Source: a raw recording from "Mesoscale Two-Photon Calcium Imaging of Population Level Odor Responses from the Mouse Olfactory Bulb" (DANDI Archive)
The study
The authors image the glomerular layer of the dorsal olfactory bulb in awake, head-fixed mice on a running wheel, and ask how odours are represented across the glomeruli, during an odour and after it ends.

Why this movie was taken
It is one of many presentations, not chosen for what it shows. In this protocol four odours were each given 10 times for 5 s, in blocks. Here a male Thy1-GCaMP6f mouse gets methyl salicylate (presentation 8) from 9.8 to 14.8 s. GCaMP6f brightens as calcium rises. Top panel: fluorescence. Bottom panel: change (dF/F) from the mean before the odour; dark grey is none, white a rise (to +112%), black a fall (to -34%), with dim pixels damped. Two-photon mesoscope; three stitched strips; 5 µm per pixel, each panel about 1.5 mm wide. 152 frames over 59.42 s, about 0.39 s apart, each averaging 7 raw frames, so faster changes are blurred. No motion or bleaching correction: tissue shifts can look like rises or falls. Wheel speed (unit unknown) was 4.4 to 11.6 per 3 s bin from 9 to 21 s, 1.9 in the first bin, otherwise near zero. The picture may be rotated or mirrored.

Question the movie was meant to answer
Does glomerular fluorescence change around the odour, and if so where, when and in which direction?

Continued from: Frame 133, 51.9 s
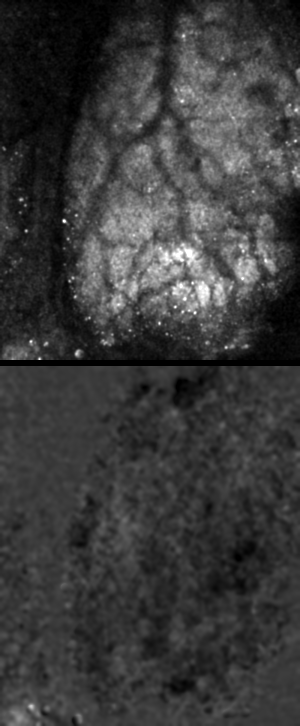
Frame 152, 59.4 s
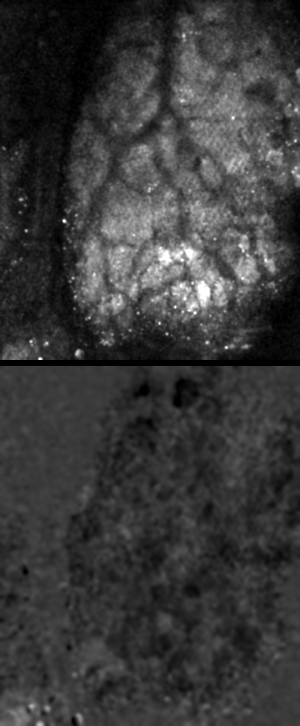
Mitral and tufted cells end the recording still fluctuating in a low state, with no sign of the odour pattern 45 s after odour-off. Calcium sags by about 18% at 53.1 s, partly recovers by 53.9 s, lifts to within 3% of baseline at 56.7 s, sags by 15 to 17% at 57.8 to 58.6 s, reaches baseline at 59.0 s and ends about 8% below it. Varying airflow-driven input remains the likeliest shared cause, and the quick recoveries argue against bleaching as the main one. A dark strip along the margin facing the other bulb deepens with both sags, so a small focal change may contribute.

Two glomeruli behave differently from the rest. The far-end one stays lower than its surroundings throughout and is still about 20% below baseline at 59.4 s, so its loss has become sustained, perhaps through reduced receptor input or slow drift there. The one beside the cluster is also low for most of this stretch, deepest at 57.8 to 58.6 s, and recovers only partly. Two small cluster glomeruli that methyl salicylate had excited stay near baseline through both sags, again suggesting separate drive.

Overall, methyl salicylate's clear effect was sparse excitation, with local suppression, ending within about two seconds of odour-off apart from one brief partial return at 20.9 s.

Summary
In the olfactory bulb, sensory axons drive mitral and tufted cell tufts inside glomeruli, while local interneurons inhibit them. The tufts, the likely source of most GCaMP6f signal here, were never steady. They dimmed broadly at 2.8 s, recovered by 3.5 s and dipped briefly at 8.7 s, before any odour. Around methyl salicylate onset (9.8 to 10.2 s), sparse glomeruli brightened strongly on both margins, in the cluster and probably in the other bulb, the strongest to about four times its resting level. The excitation sagged in all strong responders at 11.0 s, returned at 11.4 s and held to 15.0 s, while one cluster glomerulus stayed suppressed from 10.6 s. Excitation had fallen by more than half at 15.3 s, the suppressed glomerulus recovered by 15.7 s, and on average the responders matched the bulb by 16.5 s. A broad gain of 13 to 23% outlasted the odour and was lost between 20.1 and 22.0 s, near the end of running. Part of the odour pattern returned for one frame at 20.9 s. Spontaneous dips followed, deepest at 31.9 s (about 23%) and reversed by 32.3 s. Varying airflow-driven input may explain them, with some focal change.

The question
Yes, fluorescence changes around the odour, and this movie answers the question partly. The onset, place and direction of the strong responses are clear: compact glomeruli rise at 9.8 to 10.2 s, mostly persist to 15.0 s and collapse over the next second, with neighbours much less changed and the bulb shifting by no more than about 3 µm. Local suppression is visible from 10.6 s until about 15.5 s, but rests on one convincing glomerulus. The broad gain (about 22% at 10.2 to 10.6 s, then 12.6 to 19.7 s) cannot be assigned to odour. Running overlapped it, but running is not required: a different mouse that stayed still showed a broad gain of 10 to 20% from about 1 s after the same odour ended, lasting many seconds. A change in sniffing at odour-off is therefore a candidate. Falls after odour-off are also uncertain, since similar dips occur at 2.8 s and 31.9 s. Apart from a few glomeruli fading to about 17 s and the single-frame partial return at 20.9 s, the odour pattern did not recur, but one presentation cannot exclude weak aftereffects.

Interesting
1. The strongest marginal glomerulus and the patch across the gap lie at nearly the same level on facing margins at 10.2 s, and they sag at 11.0 s and recover together. They could be mirror-placed glomeruli of one receptor type. Confidence is moderate: another mouse given methyl salicylate shows a similar facing pair across the midline, but most responders share the sag. Matching odour tuning across a panel, then receptor labelling, would test this.

2. Bulb-wide dips spare or excite a few glomeruli (2.8 s, 31.9 s), and most of the clear risers in and around the cluster are ones that methyl salicylate also excites, although several strong responders fall with the bulb. They may receive input that does not follow each breath, or be released from inhibition. Confidence is moderate that these glomeruli differ, low for the mechanism. Recording sniffing, with a calcium-insensitive reference for focus, then blocking local inhibition, would separate the causes.

3. The far-end glomerulus is low at 0.0 s, recovers by 0.4 s, drops to about 30% below baseline at 15.7 and 20.1 s while the bulb around it is raised, is often low from 21.6 s and remains so at 59.4 s, partly independently of bulb-wide swings. It may have its own spontaneous input. Confidence is moderate, as local tissue shift is possible. Naris closure and long, motion-corrected recordings would test it.

